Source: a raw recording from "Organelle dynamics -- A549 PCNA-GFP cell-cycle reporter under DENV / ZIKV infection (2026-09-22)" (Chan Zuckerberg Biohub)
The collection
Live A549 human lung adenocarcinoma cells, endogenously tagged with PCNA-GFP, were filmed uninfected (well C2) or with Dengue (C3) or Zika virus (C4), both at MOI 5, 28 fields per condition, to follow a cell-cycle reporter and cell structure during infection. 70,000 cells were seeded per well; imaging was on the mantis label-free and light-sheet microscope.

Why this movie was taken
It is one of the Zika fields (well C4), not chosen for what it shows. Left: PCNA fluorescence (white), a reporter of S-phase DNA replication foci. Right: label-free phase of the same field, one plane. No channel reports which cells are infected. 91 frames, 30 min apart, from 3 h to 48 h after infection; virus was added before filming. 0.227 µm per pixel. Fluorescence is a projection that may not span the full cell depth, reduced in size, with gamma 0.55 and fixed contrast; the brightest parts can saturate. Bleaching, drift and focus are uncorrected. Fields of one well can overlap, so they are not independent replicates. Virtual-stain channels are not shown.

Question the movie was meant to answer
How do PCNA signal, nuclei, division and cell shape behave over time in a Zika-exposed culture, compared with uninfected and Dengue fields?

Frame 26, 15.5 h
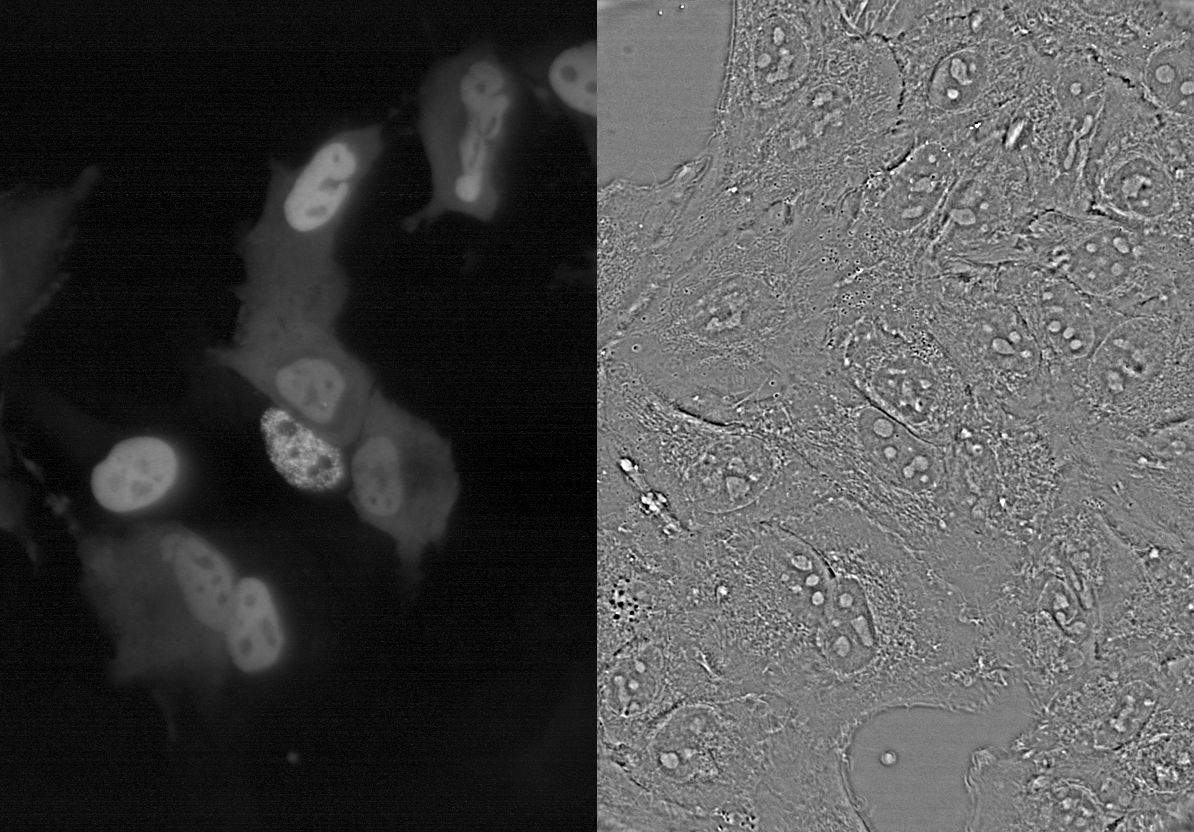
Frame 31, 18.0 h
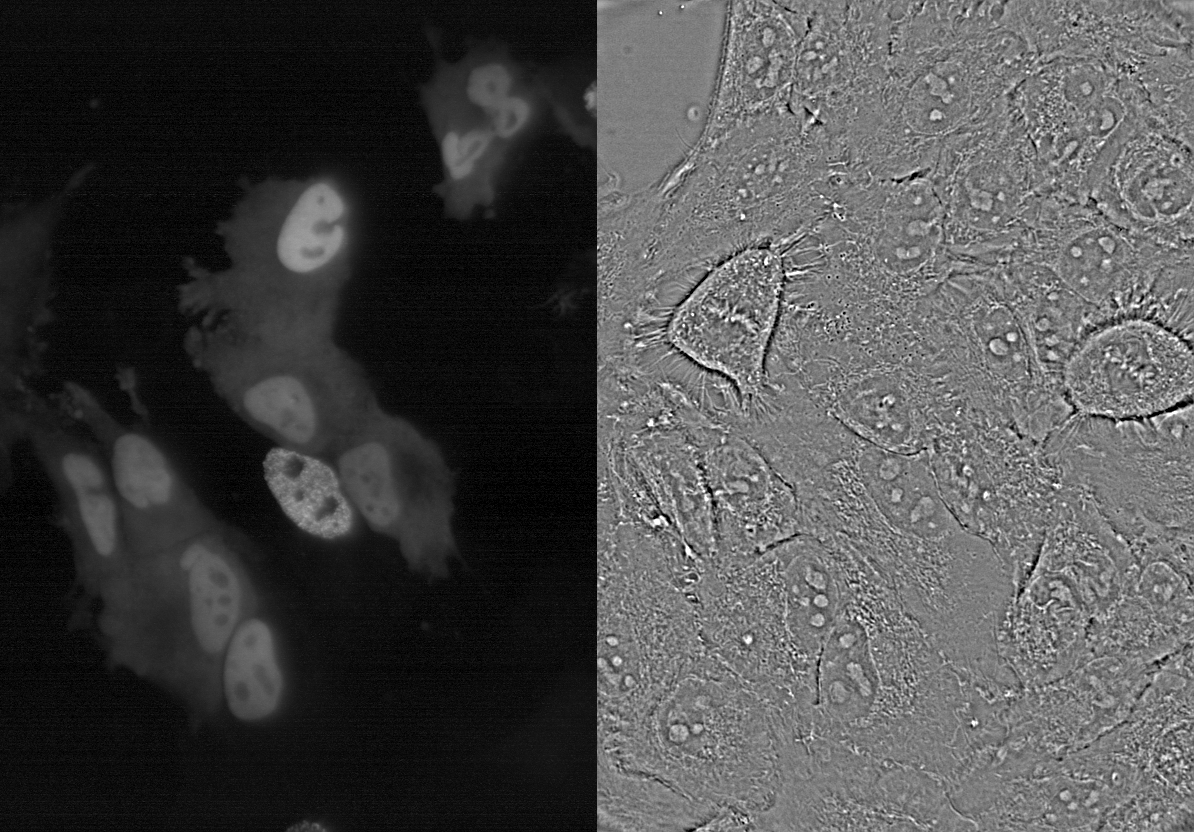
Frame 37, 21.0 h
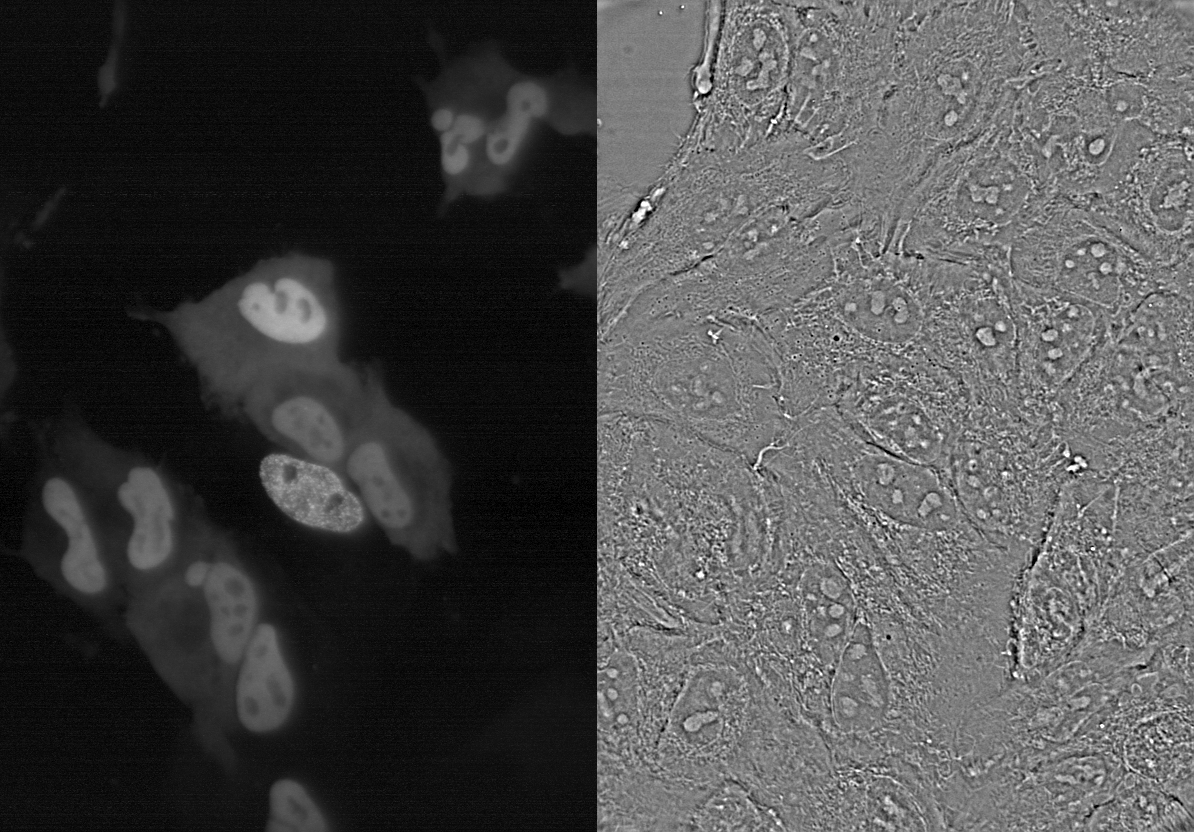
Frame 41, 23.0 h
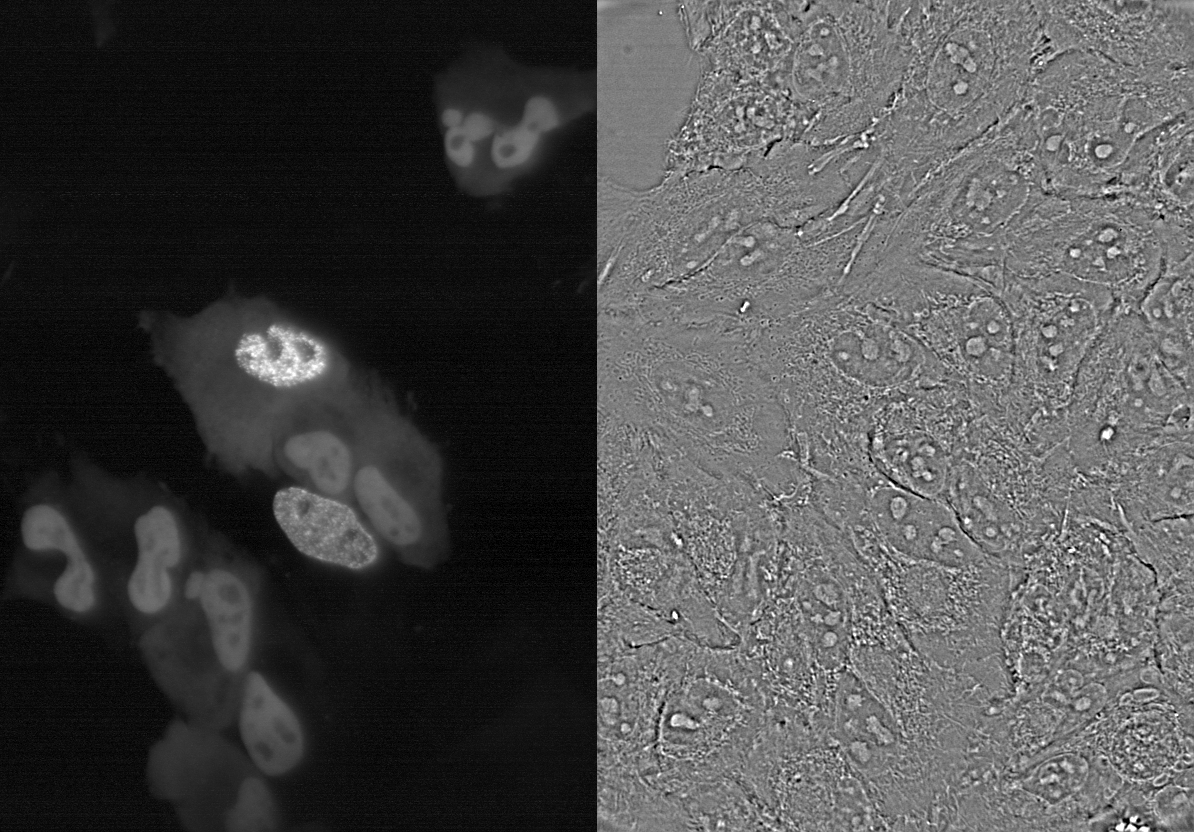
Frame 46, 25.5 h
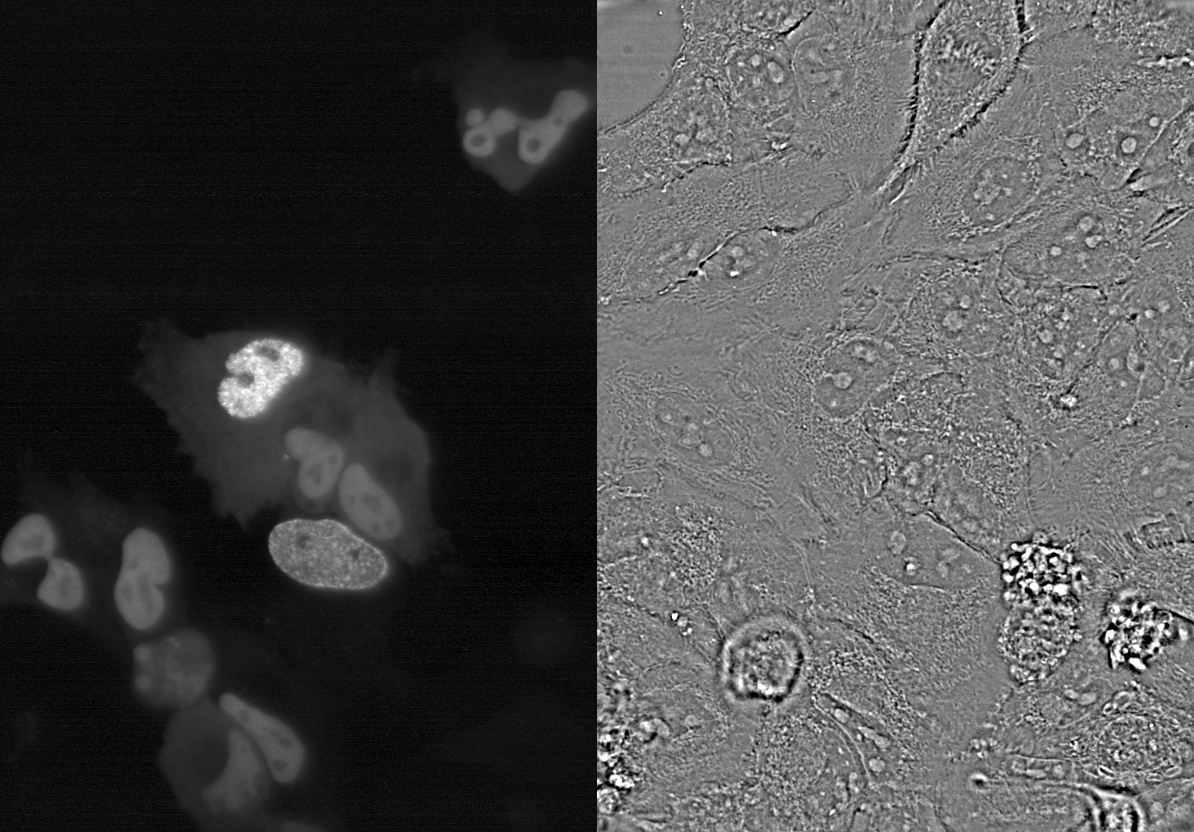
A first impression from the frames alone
One S phase lasts about 26 h and stalls in its later stages. Seen: PCNA fills this nucleus with fine foci at 14.0 h. Discrete larger foci appear at about 31 h and are lost only by 40.5 h. Two cells already replicating at 3 h in this field cleared their coarse foci by 12.5 and 14.5 h. The earlier notes give 16 to 17 h for two uninfected cells. Established: coarse PCNA clusters mark late-replicating heterochromatin. Inference: late origin firing or fork completion is slowed selectively. This could follow infection, interferon signalling, depletion of a replication factor, or damage in a cell already failing.

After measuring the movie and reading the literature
One Zika-exposed cell takes 22 hours copying DNA
In a Zika-exposed culture, one cell took about 22 hours over the DNA-copying stage that 16 fully followed uninfected cells finished in 13 to 17 hours, and it was slow well before the end rather than stuck only there; whether it was infected is unknown.

PCNA marks DNA synthesis: fine specks early in S phase, then rim and nucleolar edges, then coarse clusters (established). The first reader saw a 26 h S phase that stalls late.

What the files cannot test comes first: infection of this cell, fork speed, DNA damage and protein synthesis. The one mechanistic test available, whether the delay is selective for late S, came out against the first reader.

One nucleus, tracked without a switch, is smooth to 13.5 h, speckled at 14.0 h, coarse from about 31 h and diffuse by 36.5 h. That is 22 h. Foci re-formed at 38 h, faded to sparse dots, and the cell was dead at 41 h; the 26 h figure counts those dots.

Sixteen uninfected S phases with both ends seen took 13-17 h; eight more with one end cut gave up to 17.5 h. One control nucleus at the image edge, left out of that set, was in S for at least 18.5 h, so the ceiling is not firm. Coarse foci lasted 5 h here against 2-6 h in controls, with a normal share of S. Five of seven extra hours came earlier.

Other infected fields are mixed. In a second Zika field one S phase took a normal 15.5 h, and its neighbour was still pre-coarse about 17 h after onset when it died. In a Dengue field one took 24.5 h and one was still speckled over 35 h after onset, but two ended early, at 13 and about 11 h, without a coarse stage. Thus 4 of 7 followed late-starting S phases were long or delayed, 2 were short, 1 was uninformative. This set was noticed, not sampled.

Could the projection have produced it? It may miss depth, so cell rounding or focus can blur foci and move a stage boundary. It cannot easily add five hours between two sharp steps. It is a weaker defence for the gap at 36.5-37.5 h: field background fell then, although nucleoli stayed visible and a neighbour's edge index was steady. Intensities were linearised from gamma 0.55 and are uncorrected for bleaching.

General slowing in infected cultures is the best reading (0.6). Reduced host translation is a plausible cause (0.3), untested here. Checkpoint signalling, a rare slow cell and bystander effects remain open.

The nearest paper opened is PMC3447815, where low hydroxyurea doubles PCNA-timed S phase. What is left as new is the same kind of delay, with pattern order kept, in flavivirus-exposed A549 cells. The record reports none of this. Timing every S phase in all 84 fields with end-point antigen and EdU would settle it.

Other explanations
1. Selective late stall (first reader): coarse stage 5 h lies in the control range 2-6 h and its share is normal. For it: foci collapse and re-form at 36-38 h. 0.1.
2. S-phase checkpoint or DNA damage: low hydroxyurea doubled S length in HeLa, and Zika damages DNA in neural progenitors. Against: hydroxyurea kept an early-like pattern; this cell reached rim and coarse patterns. No damage marker here. 0.25.
3. Rare slow cell, unrelated to virus: one complete Zika case, one control well, and one control edge nucleus of at least 18.5 h. Nuclear size and ploidy were not tested. 0.25.
4. Bystander effect (interferon, debris, medium): cannot be separated without an infection label. 0.2.
5. Imaging or tracking artefact as cause of the length: both ends are sharp steps and the track is continuous. 0.03. For the 36.5-37.5 h gap alone, a focus contribution is less well excluded: 0.15.
Not mutually exclusive.

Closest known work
Nearest, opened at passages: PMC3447815, live endogenous PCNA in HeLa; S 7.2 h, low hydroxyurea at least doubles it. Same readout of prolonged S; no virus, and the hydroxyurea cells stay early-like. Left as new: prolonged S timed by PCNA in individual flavivirus-exposed A549 cells with the pattern order kept.
PMC7366693 (opened at passages): translational shutdown starves histones and slows forks in U2OS. Candidate mechanism only; no PCNA timing of infected cells in the passages read.
PMC5225315 (opened at passages): DENV and ZIKV repress host translation, DENV in A549 too, without eIF2alpha. DNA replication not measured in the passages read.
PMC9093132 (opened at passages): Zika, DNA damage and unscheduled mitosis in neural progenitors; other cell type and endpoint.
PMC9937006 (abstract only): coronavirus proteins, polymerase delta and S-phase arrest.
PMC9606669 (abstract only): Zika and double-strand breaks.
From memory, not found or tested: a report of Zika, not dengue, causing S-phase accumulation in neural progenitors.

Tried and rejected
Selective late stall: rejected on stage shares. Track switch: rejected. First segmentation split coarse nuclei; merged and relinked, checked on strips. Not counted: dead nuclei or jumps flagged as S or dips (C4_0056 track 7 after frame 48, C3_0147 track 1 after frame 76, main track 19 after frame 63); short broken control tracks without a coarse call, including one in C2_0178 (frames 60-79, one dip at 66) left unresolved. Sparse last dots also occur at the end of control S phases, so the dots after frame 72 are not abnormal by themselves. The two Zika cells already in S at 3 h had coarse stages of about 2-3 h, but their full length is unknown. A folder of a movie I did not open was on disk and was not used. Three Zika fields remain unopened.

